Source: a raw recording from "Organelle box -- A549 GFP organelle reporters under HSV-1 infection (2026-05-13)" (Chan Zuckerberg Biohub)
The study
Live A549 human lung adenocarcinoma cells, each well carrying one GFP-tagged organelle marker, are left uninfected or infected with mCherry-tagged herpes simplex virus 1 (HSV-1) at MOI 3 and imaged on a spinning-disk confocal. The collection covers eight markers, so that different organelles can be followed with and without virus.

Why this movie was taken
It is one of 16 infected fields of well C4 with the EEA1 marker; nine uninfected fields (well D4) are the control. It was not chosen for what it shows. Four panels show one field: top left, GFP-EEA1 (early endosomes), a maximum projection that may not span the cells' whole depth; top right, label-free phase reconstructed from brightfield, one plane; bottom left, the virus's mCherry, which fills infected cells, one plane; bottom right, Hoechst (DNA), one plane. There are 8 frames, at 0, 3, 6, 9, 12, 15, 18 and 21 h after virus was added; 0.352 µm per pixel. Cells can move, divide or detach unseen between frames. Fluorescence is reduced in size and shown with gamma 0.7 at fixed contrast; the brightest parts can saturate. Bleaching, drift and focus are not corrected. Fields of one well may overlap and are not independent replicates.

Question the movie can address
Do the EEA1 signal, cell shape, nuclei and viral mCherry change over 21 h after virus is added, and if so, when and in which cells?

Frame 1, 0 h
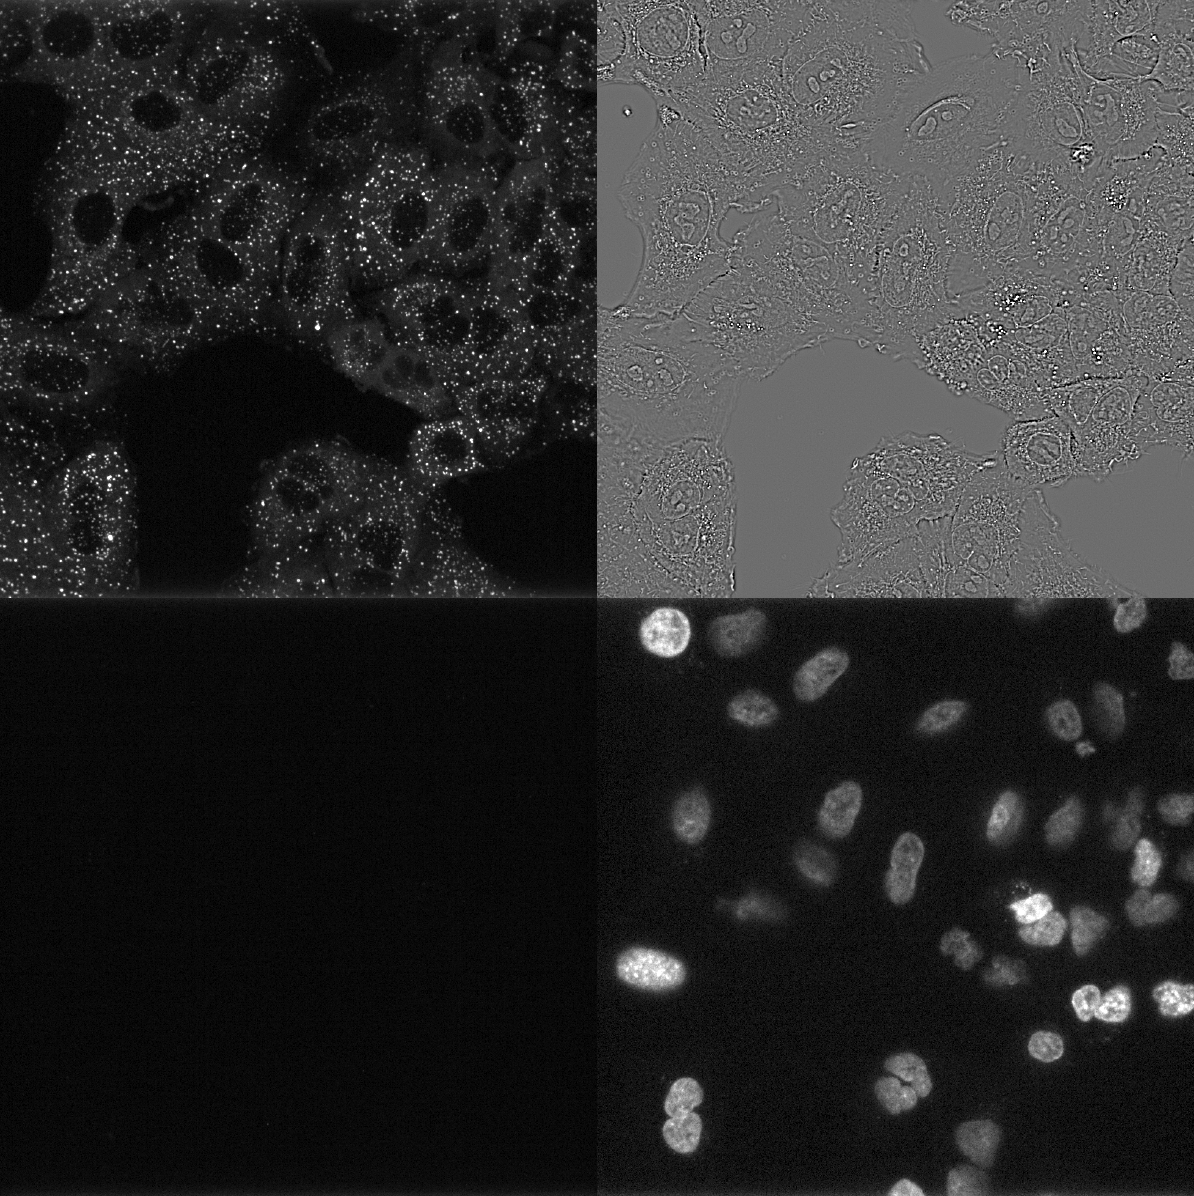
These A549 lung epithelial cells are sorting freshly internalised cargo through early endosomes. EEA1 is a tether that binds Rab5 and the lipid PI3P on these membranes and helps them dock and fuse, and it cycles between membrane and cytosol. GFP-EEA1 shows both pools here: discrete puncta scattered from the perinuclear region to the cell margins, over a faint cytosolic haze, with the nuclei mostly dark. Puncta number and brightness differ between neighbours, probably reflecting both expression level and endocytic activity.

The cells are well spread and form a sheet with open gaps, their edges thin and flat, and phase resolves clear nuclear outlines and nucleoli. Hoechst shows mostly smooth oval nuclei, but several are lobed or paired and a few are small, bright or irregular, so nuclear abnormality here precedes any viral effect.

HSV-1 enters by fusion at the plasma membrane or from endosomes, depending on cell type, and then delivers its DNA to the nucleus for transcription and replication. No mCherry is detectable in any cell, as expected before viral gene expression; this does not show which cells have taken up virus. The experiment now asks whether endosomes, nuclei and adhesion change as mCherry appears.

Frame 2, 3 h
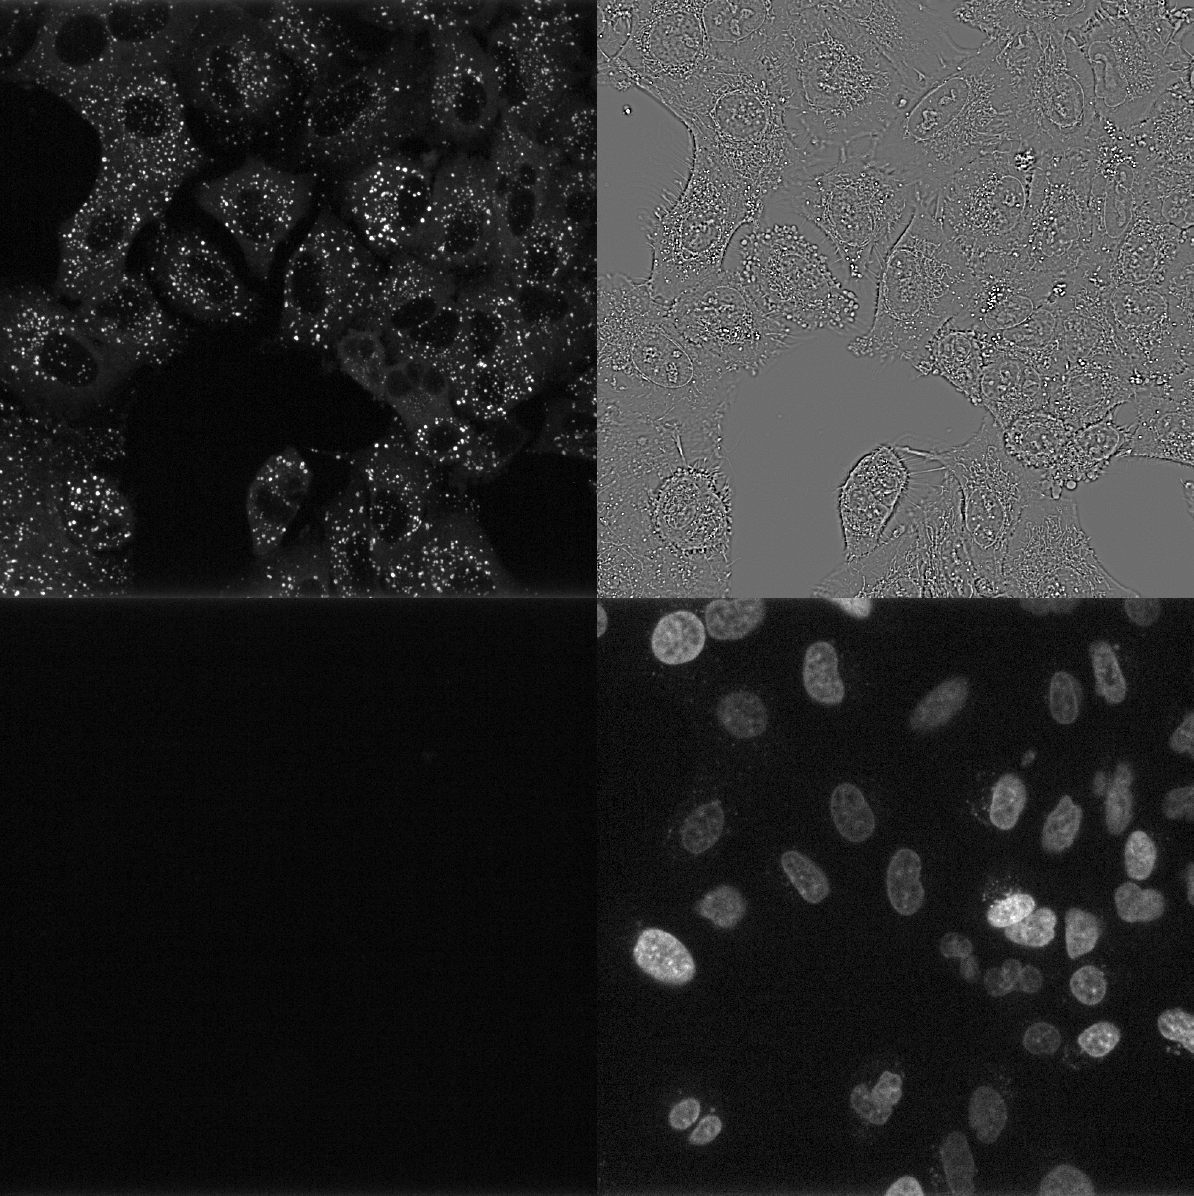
The cells are pulling in and loosening their contacts before viral mCherry is detectable. Central neighbours have separated, one with a beaded margin, and a cell beside the lower gap is now narrow and compact, with thin strands nearby that are probably retraction fibres. Other cells stay spread, so the response is uneven.

Early endosomes are reorganising too. In several cells GFP-EEA1 has shifted from many fine puncta toward fewer, larger, brighter ones, often near the nucleus. This could mean more endosome fusion or clustering, or slower cargo exit, though a contracting cell also crowds its endosomes together.

Three uninfected fields do neither: over the same 3 h their cells cover slightly more ground, and their brightest puncta become scarcer rather than commoner. Viral entry or early gene expression is therefore the better explanation for both changes, although the inoculum itself is not controlled for. Most nuclei remain intact, without chromatin rims. Their crisper outlines probably reflect focus, and the tiny Hoechst spots beside some occur beside uninfected nuclei as well, so they are not evidence of viral DNA.

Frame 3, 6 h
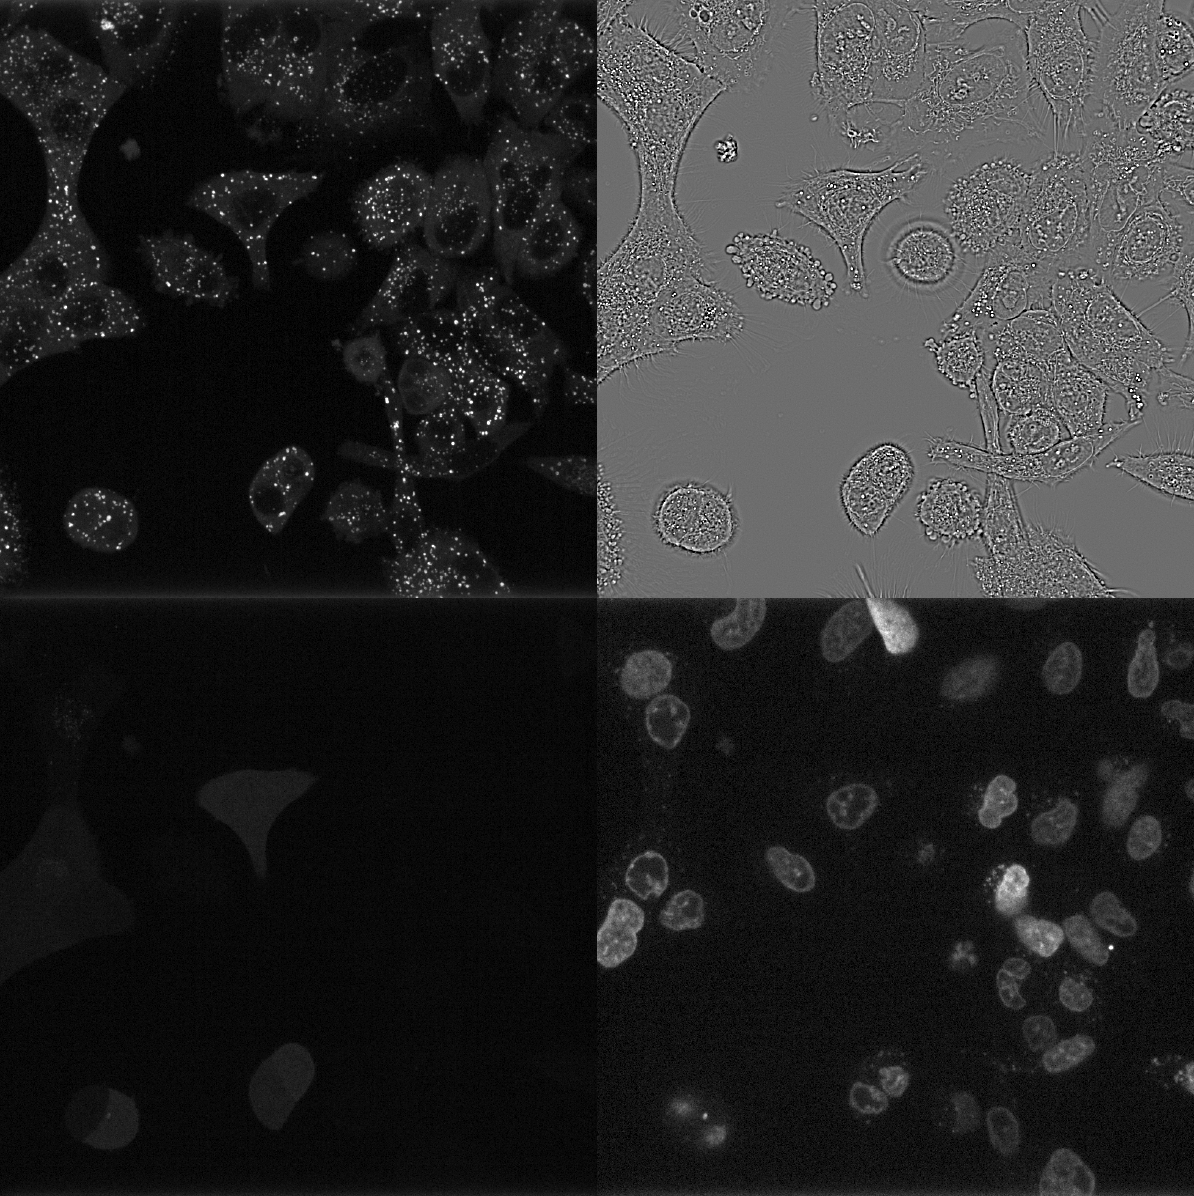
HSV-1 is now expressing genes in some cells, and their nuclei look reorganised by viral replication. Viral mCherry fills the triangular central cell, the narrow cell and the round body by the lower gap, and more faintly part of the left-hand group. A sharp midline divides the round body, one half more than twice as bright as the other, so it is two apposed cells. In the triangular and narrow cells and the left-hand group, Hoechst has gone from fairly even to a rim with a few inner clumps. In HSV-1 infection, expanding replication compartments displace host chromatin this way (PMC6832731); they are not labelled here. The round pair's nuclei are too blurred to judge.

Adhesion fails more widely: cells cover about half the field, down from 70% at 3 h, while uninfected sheets stay intact. Many cells have narrowed or rounded, and fibres fringe several. The narrow and triangular cells pulled in before mCherry appeared, consistent with an early infection effect. The beaded cell is barely above background in mCherry, so it is probably at an earlier stage; a newly rounded cell is dark.

EEA1 puncta persist in mCherry-positive cells, so early endosomes have not collapsed; rounding stacks them in projection, so fewer puncta need not mean fewer endosomes.

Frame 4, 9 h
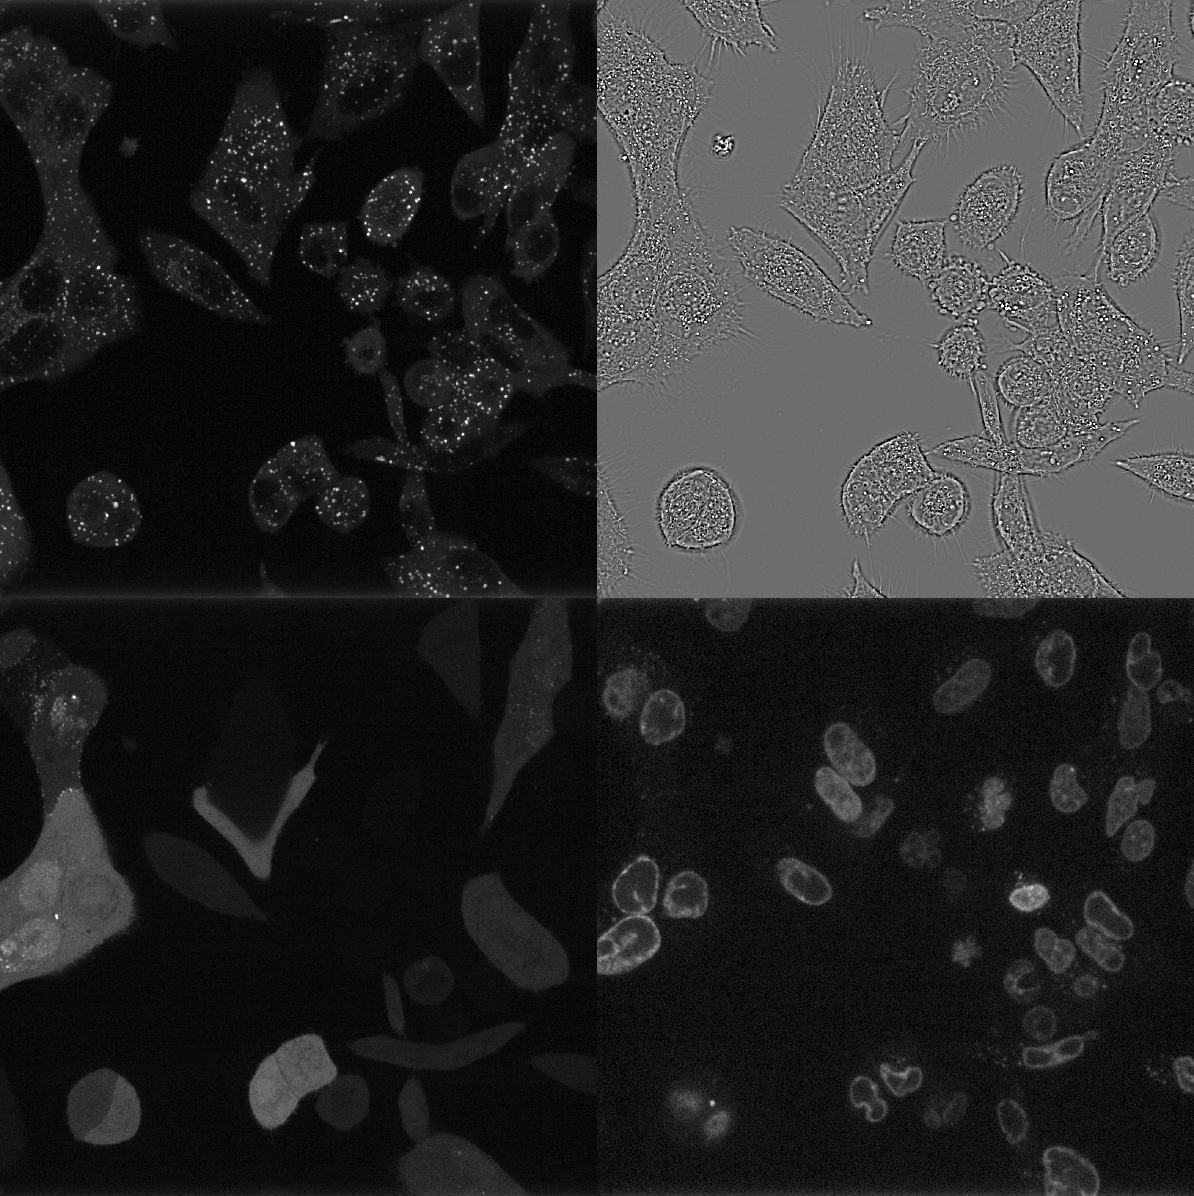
Viral gene expression is spreading and intensifying, at a different stage in each cell. mCherry rises sharply in the left-hand group and the narrow cell, and appears in many neighbours; the formerly beaded cell, barely positive before, is now clearly so. That cell is a smooth spindle with chromatin at its nuclear rim, supporting an earlier infection stage. The left-hand nuclei look larger and clearer inside, as expected if replication compartments keep expanding.

Both halves of the round pair brighten but keep their sharp midline, so they still do not share cytoplasm. In contrast, even mCherry around several left-hand nuclei could reflect fusion or matched expression. The upper-left and upper-right elongated cells also carry mCherry puncta, possibly virus-related or lysosomal.

Shape change is not simply progressive rounding: a large, weakly mCherry-positive cell now overlaps the triangular cell, leaving it as a V, and the newly rounded cell has become angular, still without clear mCherry.

EEA1 puncta are dimmer and finer in the left-hand group and the spindle, with some fine reticular signal near nuclei, but bright in the round pair. Summed punctate signal per cell area is down about 40% since 0 h, against about 20% in uninfected fields, so early endosomes are probably losing EEA1 beyond bleaching.

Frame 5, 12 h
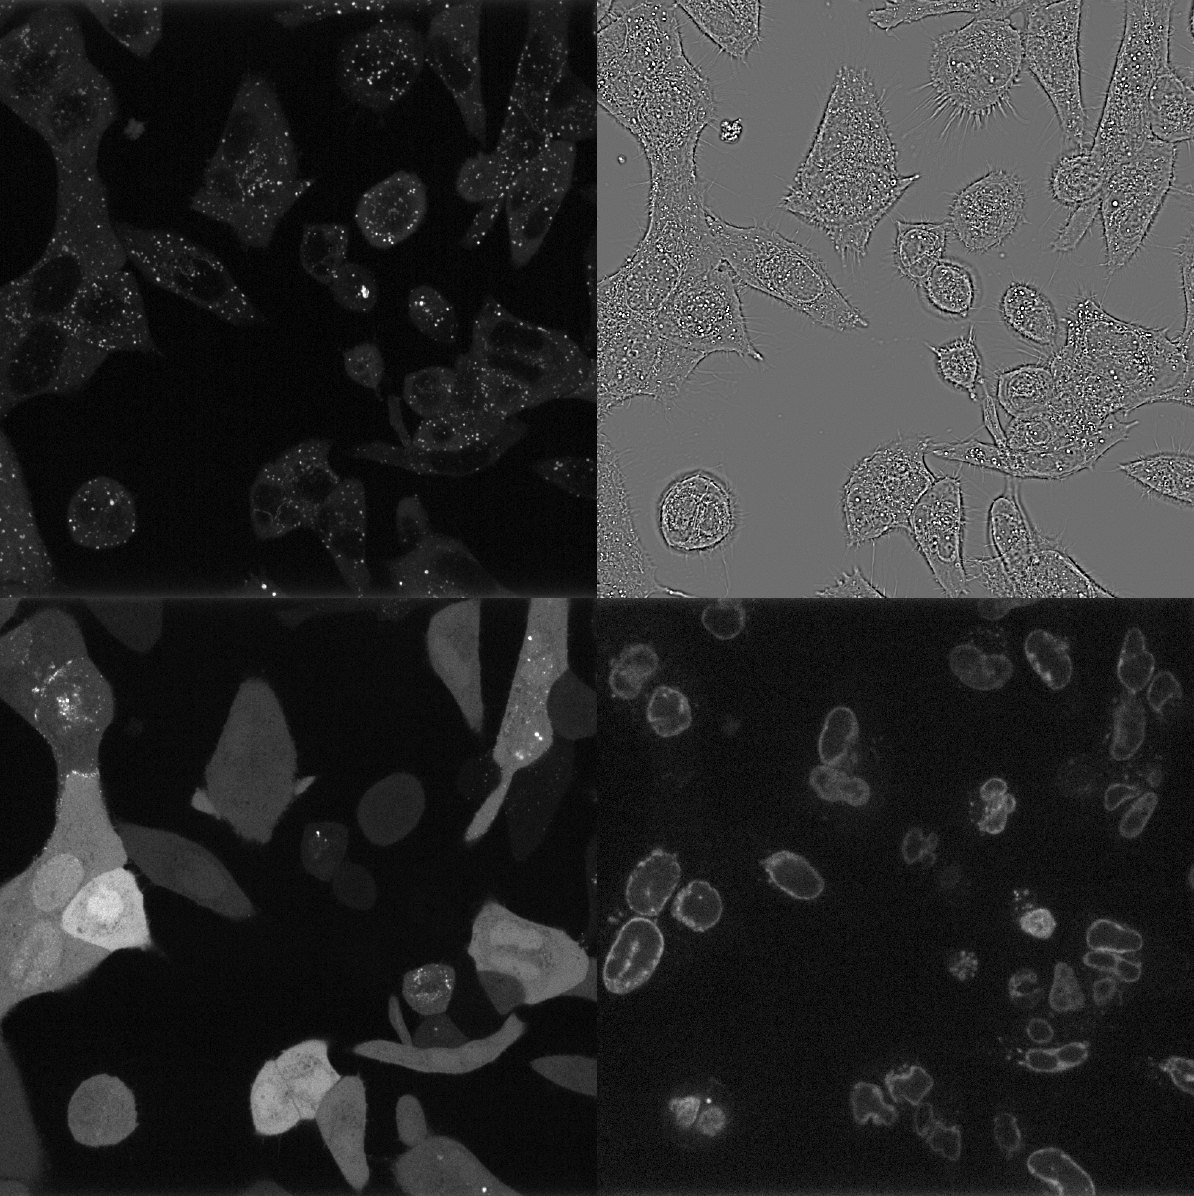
HSV-1 gene expression has now reached most of the field, and marginated chromatin follows it. The large cell over the V has gone from barely detectable to moderate mCherry, with one nucleus now clearly rimmed, and the oval central cell and small angular neighbour have become faintly positive. Staggered onset could reflect different viral doses, host states or secondary spread; in other HSV-1 cultures onset varies by more than 3 h even at similar dose (PMC5671993).

One left-hand cell is now much brighter than its neighbours, with a sharp border and nuclear mCherry; its earlier match was therefore not shared cytoplasm. Conversely, the round pair has lost its midline, but both halves are brighter than either was at 9 h, so the dimmer one catching up explains this as well as fusion does. mCherry puncta mark one upper-left contact and several cells.

EEA1 puncta dim and become finer across many cells. Summed punctate signal per cell area is about 40% of its starting level, while uninfected cells keep about 80%, so reduced membrane recruitment is likely. Two compact central cells instead hold large EEA1 clumps, one without clear mCherry, so clumping does not track reporter level. Meanwhile, the cell beside the lower bright pair re-spreads as its mCherry rises: infection is not driving uniform rounding.

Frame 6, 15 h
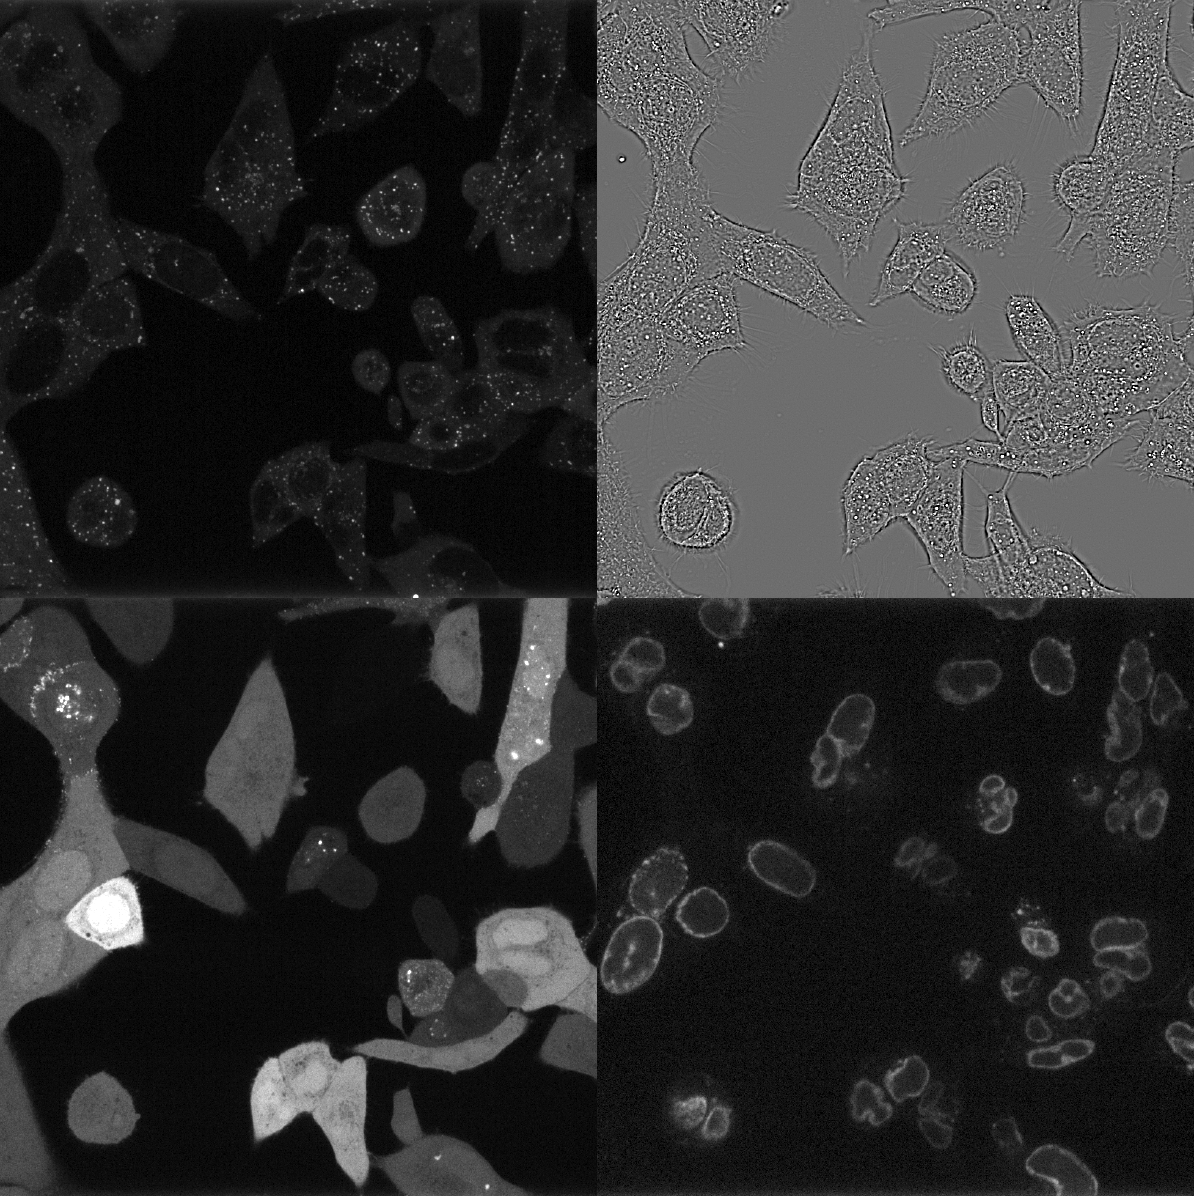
HSV-1 gene expression keeps rising at different rates. The brightest left-hand cell now saturates over its nucleus, and the large right-hand cell shows two nuclei brighter than its cytoplasm. Small proteins such as free mCherry cross nuclear pores, so this may reflect an enlarged, organelle-free nuclear volume rather than targeting. The spindle cell's nucleus has a smoother, emptier chromatin rim and has grown from about 250 to 400 µm² since 6 h.

The cell beside the lower pair now approaches it in mCherry. The pair has brightened too, which favours independent catch-up over fusion. Little of the triangular cell still shows beside the large cell that overlaps it, and a blurred Hoechst glow lies there, so it is probably rounding up above or within that cell, out of plane.

EEA1 clumping proves reversible: both compact central cells have spread or elongated, their large clumps replaced by smaller puncta. Geometry probably contributed. The brightest left-hand cell has lost many puncta while the oval cell keeps bright ones, and uninfected puncta stay bright, so bleaching does not explain the loss.

The fringed upper cell re-spreads and touches its neighbour as a very faint, cell-shaped mCherry signal appears, so rounding there was not terminal. In contrast, the small cell beside the lower-right cluster, with clumped chromatin since 6 h, stays compact without clear mCherry, possibly from stress or abortive infection.

